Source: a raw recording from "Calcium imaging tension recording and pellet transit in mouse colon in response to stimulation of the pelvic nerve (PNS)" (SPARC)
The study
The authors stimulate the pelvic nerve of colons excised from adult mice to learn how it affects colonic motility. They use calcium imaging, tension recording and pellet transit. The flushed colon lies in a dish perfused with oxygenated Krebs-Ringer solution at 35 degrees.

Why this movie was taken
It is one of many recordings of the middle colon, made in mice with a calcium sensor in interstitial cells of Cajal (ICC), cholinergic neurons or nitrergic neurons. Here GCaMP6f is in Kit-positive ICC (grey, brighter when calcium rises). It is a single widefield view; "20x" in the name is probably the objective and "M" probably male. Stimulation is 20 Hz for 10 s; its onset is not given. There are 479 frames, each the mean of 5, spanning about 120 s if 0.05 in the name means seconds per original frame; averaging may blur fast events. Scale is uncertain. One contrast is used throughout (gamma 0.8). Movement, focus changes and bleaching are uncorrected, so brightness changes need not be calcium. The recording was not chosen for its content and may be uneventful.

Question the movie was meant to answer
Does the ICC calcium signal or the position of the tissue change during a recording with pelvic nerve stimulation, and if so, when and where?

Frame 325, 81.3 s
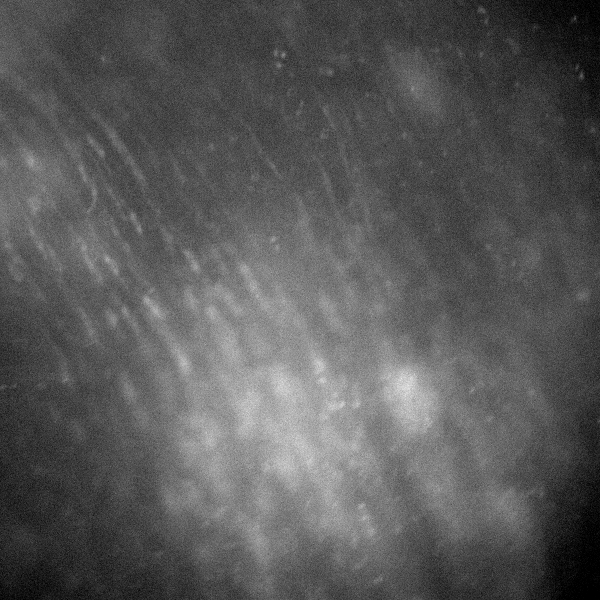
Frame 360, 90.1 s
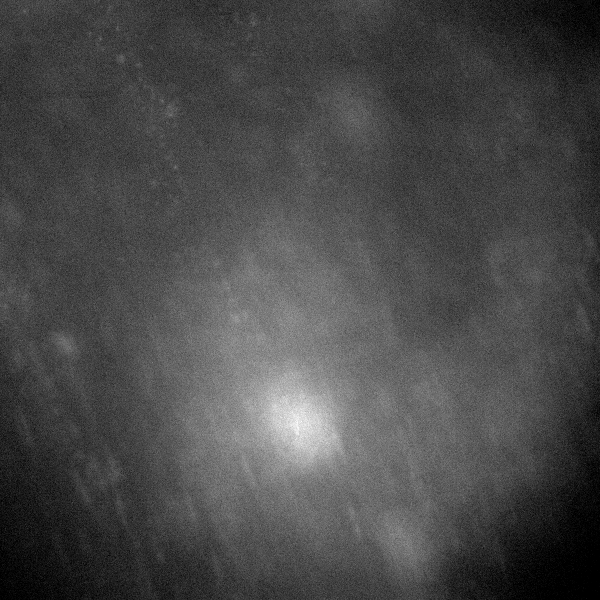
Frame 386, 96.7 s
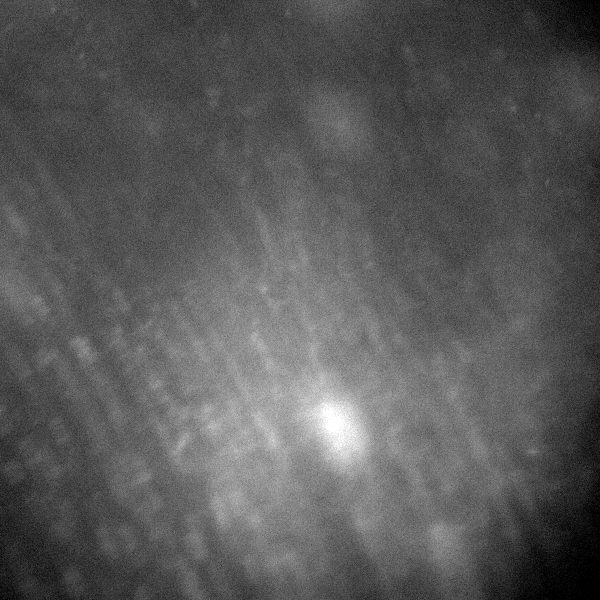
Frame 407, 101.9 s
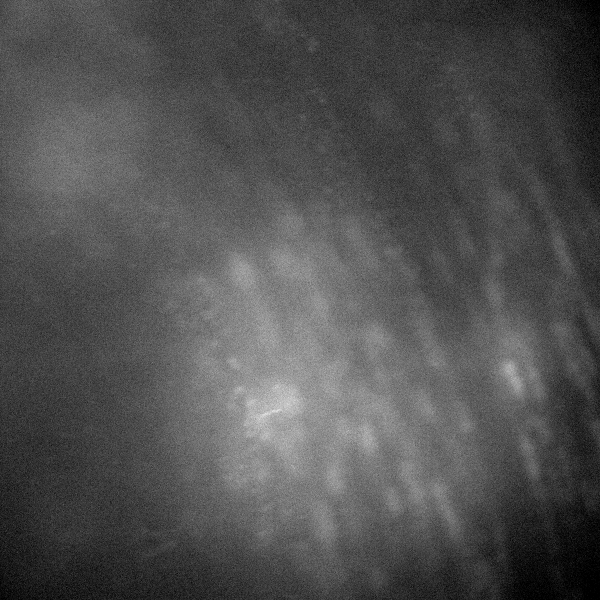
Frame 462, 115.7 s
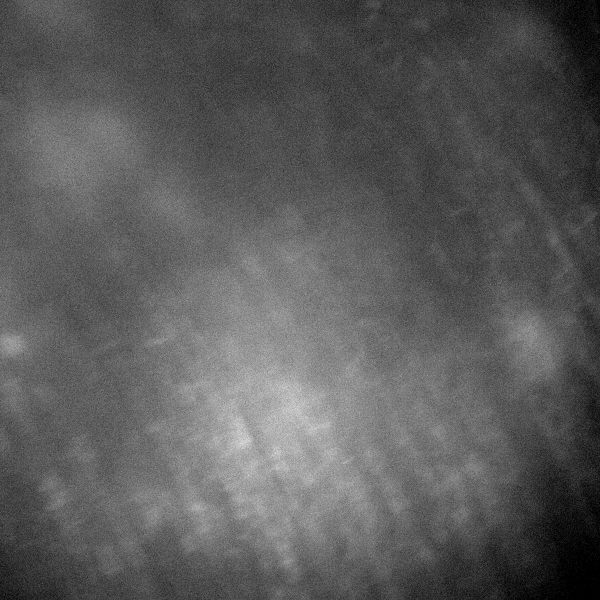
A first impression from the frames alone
ICC calcium waves reverse direction late in the recording and can switch back within seconds. Seen: earlier directed waves, including those at about 60-83 s, light left rows before right. At 85.6-90.1, 91.6-92.4, 106.4-109 and 110.8-112.5 s the order is right to left, with a left-to-right pass at 99.4-101.9 s. During 85.9-90.1 and 106.4-110 s the wall is nearly still, and broad regional light rises in the same order, so sliding or loss of focus explains the sequence poorly. Known: coupled pacemaker networks can change their leading site. Inference: a second site on the right sometimes leads, perhaps as an after-effect of the large contraction. Spontaneous wandering is equally possible without a control.

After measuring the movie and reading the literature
Gut pacemaker waves sometimes reverse direction between beats
In one two-minute recording of mouse colon, calcium waves in pacemaker cells ran left to right wherever direction could be measured well in the first 85 seconds (5 of 5) and then went both ways (3 rightward, 3 secure leftward); two-way movements and frequent direction changes are already reported for such gut ripples, and a role for the nerve stimulus is untested.

Pacemaker cells of the colon wall fire in waves that sweep the muscle about every four seconds. Do those waves turn round late in this recording, and is nerve stimulation why? The second half cannot be tested: there is no unstimulated control, no TTX, no paralysis, and every wave enters from outside the view.

The turning round is real. In 3 of the 4 leftward waves named, it is secure: rows light first at the far right and the front crosses left at 85-90 s, 106-110 s and 110-113 s. The first two fit fronts of about 230-310 px/s on tissue drifting at 3 and -7 px/s; the third began while tissue was nearly still. Synthetic waves were recovered correctly, while sliding a bright image gave weaker false fits along the slide. The wave at 91-92 s looks leftward, but moved with the tissue. Of 12 well-fitted main waves, 5 of 5 before 85 s ran rightward; afterwards 3 ran rightward and 4 leftward, one doubtful. Ten more main waves had no clear fit, several early ones with a weak leftward sign, though by eye they run rightward. The quickest switch, seen once, took one cycle at 105.5-106.2 s. Quarter-second averaging cannot reverse fronts that take two seconds to cross.

Elsewhere the picture is mixed. Well-fitted leftward waves number 4 of 11 in 0520, 3 of 11 in 0519 and 0 of 11 in 0516. In two dimensions only one of these, 0519 at 48-51 s, is strong in cell detail with a front far faster than the drift; others are weak or contradicted by broad light, which proved unreliable in sliding tissue.

The likely source paper puts stimulation at 30 s. Leftward waves in 0520 at 27 and 29-31 s would argue against a nerve effect, but are weak. In the main movie and 0519 leftward waves come only after 30 s, as an after-effect would predict, yet in the main movie the first comes 55 s later with rightward ones between. So a bias after contraction is neither shown nor excluded.

The behaviour is of a known kind. The nearest paper, on rat colon, says ripples paced by submuscular ICC change direction frequently and run mostly retrograde after large contractions. The presumed source paper reports TTX-resistant movements both ways and links them to ICC. ICC-SM waves at about 15/min are published. What remains is a view of the reversal in ICC calcium itself, secure in one movie. The best reading, inferred, is ordinary wandering of the leading pacemaker region.

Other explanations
1. After-effect of the evoked contraction (anal-side leading sites favoured afterwards), about 35% as a contributing bias, compatible with the main explanation. For: well-fitted leftward waves only after 30 s in the main movie (0 of 5 before 85 s) and 0519 (0 of 7 through 31 s, then 3 of 4); rat LDCs are always followed by mostly retrograde ripples for 30-60 s. Against: 0516 0 of 11; in the main movie the first comes 55 s after the presumed stimulus and rightward waves intervene; 0520 has leftward waves at 27 and 29-31 s (weak). No control.
2. Sliding or refocusing tissue, about 3% for the three secure waves; a fair rival for 91-92 s and 95-97 s. For: sliding gives false directions, and broad light misleads in moving tissue. Against: drift 3 and -7 px/s, near rest in the third until after the front has started.
3. Tilted focal plane, under 3%. For: curved field with blur. Against: the same region shows both orders.
4. Rotating or re-entrant wave, about 7%. For: only a patch is seen. Against: no rotation in view.

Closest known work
Nearest: PMC3618275 (opened, passages). Whole rat colon; ripples of about 9.5/min at ICC-SMP slow-wave frequency go antegrade, retrograde or both, "often propagate retrograde but are seen to change direction frequently", persist in TTX, and run mostly retrograde for 30-60 s after LDCs. Same: reversal and post-contraction tendency. Differs: rat, mainly proximal, diameter maps. Left as new: only that the reversal is seen in ICC calcium, cell by cell, in mouse mid colon, in one movie securely.
PMC11937701 (opened, passages): same preparation; bidirectional myogenic movements and ICC responses of similar rate. Differs: no wave-by-wave ICC direction in the passages read.
PMC7806270 (opened, passages): propagating ICC-SM calcium waves, about 15/min, mouse proximal colon. Differs: no reversal in the passages read.
PMC4740389 (not opened; search text): coupled-oscillator model of small-intestine ICC.

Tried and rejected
- Broad light in sliding tissue is unreliable: under fixed uneven illumination it tends to point against the drift. In 0516 it pointed left at 83.7-86.7 s (R2 0.92, drift +29) and 111.8-114.8 s (0.77, drift +37) while cells lit left to right. I therefore do not count broad light at 110-113, 78-84 or 99-103 s in the main movie.
- Other movies, leftward waves checked in 2-D. 0520: 27 s detail 0.19, broad 0.42, both left, drift +13; 29-31 s detail left, broad right; 61-64 s detail left 0.48, broad right 0.67, drift -14; 67-71 s detail left 0.19, broad right; 113-118 s detail left 0.20, broad left 0.78, drift +8. 0519: 48-51 s detail left 0.69 at 470 px/s, drift -14, broad 0.07; 68 s detail R2 0.00; 83-86 s detail left 0.42, broad left 0.86, drift +33; 95-98 s and 110-114 s contradictory. Only 48-51 s in 0519 is strong in detail with a front far faster than the drift. 0516 at 7 s: leftward r -0.75 but moving 59 px/s, not counted.
- Early moving epochs of the main movie (0-16, 20-26 s): low R2 and mixed signs.
- A check gave no output; replaced by the lighter a check.
- Stop of the left-entering wave at 105.5 s as conduction block: not pursued, drift -30 px/s and focus not excluded.
- Waves in a check were chosen by hand from a check, so they are examples, not a rate.

